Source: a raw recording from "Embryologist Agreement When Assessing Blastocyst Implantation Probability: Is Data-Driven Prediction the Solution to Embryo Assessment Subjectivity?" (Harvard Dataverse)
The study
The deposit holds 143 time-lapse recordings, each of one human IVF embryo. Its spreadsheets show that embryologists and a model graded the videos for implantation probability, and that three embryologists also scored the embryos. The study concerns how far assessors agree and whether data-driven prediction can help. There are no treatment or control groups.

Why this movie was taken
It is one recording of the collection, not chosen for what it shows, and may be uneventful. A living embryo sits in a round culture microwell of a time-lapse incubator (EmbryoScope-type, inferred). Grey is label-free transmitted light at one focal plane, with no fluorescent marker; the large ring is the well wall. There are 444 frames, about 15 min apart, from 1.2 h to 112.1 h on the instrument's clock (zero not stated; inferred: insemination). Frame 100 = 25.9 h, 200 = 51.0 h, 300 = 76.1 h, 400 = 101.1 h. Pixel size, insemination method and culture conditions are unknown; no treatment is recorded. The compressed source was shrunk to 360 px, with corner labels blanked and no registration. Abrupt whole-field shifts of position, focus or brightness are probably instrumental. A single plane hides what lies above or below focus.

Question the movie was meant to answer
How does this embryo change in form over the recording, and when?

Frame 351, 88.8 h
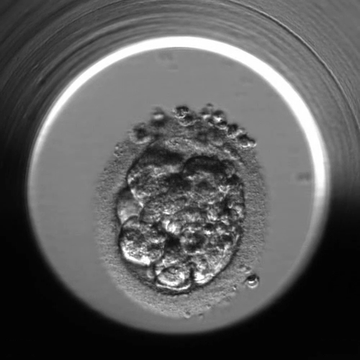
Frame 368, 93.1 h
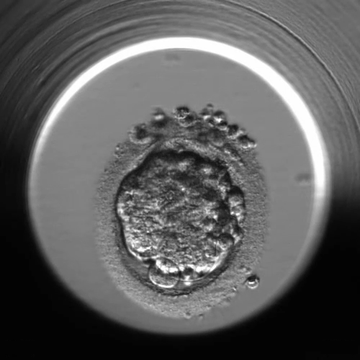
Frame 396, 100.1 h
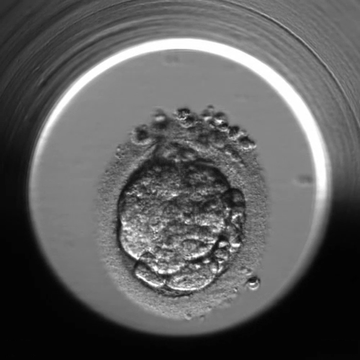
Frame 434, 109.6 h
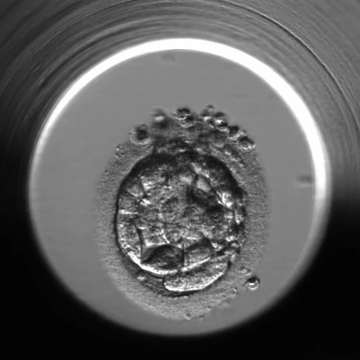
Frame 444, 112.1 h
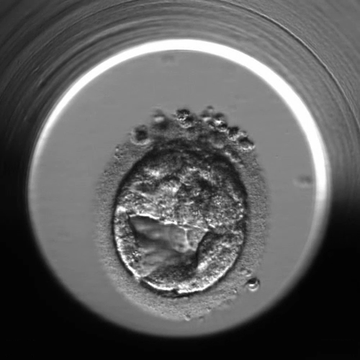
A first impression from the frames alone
The whole row of flank lobes disappears as the blastocoel opens. Seen: rounded lobes line one flank from 93.1 h and remain at 109.6 h, but at 112.1 h that flank has an almost smooth outline. The notes follow the large excluded crescent, not this loss. Inference: the expanding wall may squeeze the lobes flat or out of focus, they may lyse, or trophectoderm may engulf or incorporate them. Clearance within about 2.5 h after more than 15 h of persistence would be fast. Phagocytosis by embryonic epithelium is known in other embryos but is not shown here.

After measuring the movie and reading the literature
Fragments probably flatten against the shell, not vanish
As a human embryo fills with fluid, a row of small cell fragments beside it flattens over a few hours and stops showing at its outline; in one sister embryo similar bumps came back on the same side when it briefly deflated, so squashing is more likely than removal, but that was not tested in this embryo.

What is untested comes first. The main movie ends at 112.1 h with no collapse, in one focal plane and without a label, so nothing here shows whether the flank lobes of this embryo persist, are engulfed or lyse.

What is seen: fragments and small cells excluded from a compacting human embryo line the right flank in the perivitelline space, the gap between embryo and zona, from about 90-93 h. Their outline is lost as the blastocoel opens. It is lost gradually: the bodies flatten from about frame 424, several are outlined at 438-439, and a granular rim remains at 440-444. Notch depth fell from 2.2 px (430-433) through 1.33 (437-439) to 0.90 (444), and the notched fraction from 0.27 to 0; single frames vary with the settings. Lobe-scale contrast also fell by about a fifth, so the pixels do not prove that the material is kept. Fixed objects moved no more than 0.4 px and there was no focus jump, but one plane could still hide bodies that slid away.

The nearest test is another embryo. In JRHE_458 fragments on one flank were pressed into a granular layer and the outline became smooth. In the one clear collapse seen (1 of 1, in 1 of 2 other movies) lobed bodies showed on that flank in the first collapsed frame, while the right and bottom walls stayed smooth by eye. Notch depth went 0.10, 1.19, 1.28 and, four frames after collapse, 0.25 px; a changed limit gave 0.46, 1.15, 3.17 and 0.19. The well was still. My measured control on the fragment-poor flanks failed because the edge finder caught zona grains, so flank specificity rests on the eye. In LKBG_665 a fragment mass at the top remains a flat dark crescent after cavitation, by eye.

I infer flattening for the main movie at about 75%. Displacement out of focus may add to it. Engulfment of some fragments is not excluded (about 10%): mouse blastomeres internalise a fifth to a quarter of apoptotic nuclei. The premise of a fast clearance is not supported, since clearance itself is not shown.

The masking is known. A review of human embryo fragmentation says that exclusion is usually not very visible as the blastocoel increases and becomes so at collapse (PMC8836137); in cattle, mechanical hatching found fragments in more than 42% of expanded blastocysts (PMC7813684). What is left is only the timing in this embryo. The dataset record says nothing on it, and the source paper could not be found. A focal series, or a recording that runs on to a collapse, would settle this embryo.

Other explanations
Displacement out of the single focal plane: partial cause about 30%, main cause about 8%; no focus jump, but bodies could slide up or down, and the fall in rim contrast fits it too. Engulfment or incorporation by trophectoderm: main cause about 10%; trophectoderm can engulf particles and dead cells; against, graded flattening of the row and the JRHE_458 return, which is another embryo. Lysis: about 3%; no ghosts or sudden loss of bodies seen, and the fall in contrast would fit. Lobes are bulges of trophectoderm smoothed by stretch: about 3% for the row as a whole; several bodies lie separate outside the mass. Recording artefact: about 1%; fixed objects stay put.

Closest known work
Nearest: PMC8836137 (opened in passages; review of human embryo fragmentation): exclusion of fragments is usually not very visible when the blastocoel increases and is more visible at collapse or contraction, when cells, fragments or debris become clearly visible in the perivitelline space; the text points to its Figure 3 (not viewed). Same phenomenon; what is left is only a frame-by-frame timing in one embryo and one collapse in another. PMC7813684 (opened in passages; bovine): expansion makes the space very small and fragments hard to identify; mechanical hatching found them in >42% of expanded blastocysts. PMC9883889 (opened in passages; human time-lapse): excluded or extruded blastomeres stay out of the blastocyst; not about masking. PMC8085119 (opened in passages; mouse): 20-26% of apoptotic nuclei internalised by neighbours, about 9.5% extruded; supports the engulfment rival in principle. PMC13059644 (opened in passages): collapse correlates with fragmentation. PMC10310642 (abstract only): debris left in the zona after hatching.

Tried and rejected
Segmentation by local deviation caught corona and zona. First polar edge finder gave roughness 4.0-4.6 px up to frame 441 and 2.6 at 442-444, an abrupt fall, but it dropped into dark gaps. Third version took wrong envelopes at 435, 437, 438, 440 and found no edge in JRHE_458. A check is used, with limits: imperfect envelopes at some frames, and the JRHE radius saturates at a 95.5 px cap at 420-424. Raising the cap kept the direction. The measured controls on the fragment-poor JRHE flanks failed: the edge caught fixed zona grains, and notch values were high with and without collapse (right 2.81 at 424, 3.07 at 425; bottom 0.46 to 2.66). Taken at face value the bottom value goes against flank specificity; the plot shows the spikes lie in the zona, and by eye that wall stays smooth. I had first read the rim contrast as unchanged; over all frames it fell, and that claim is withdrawn.

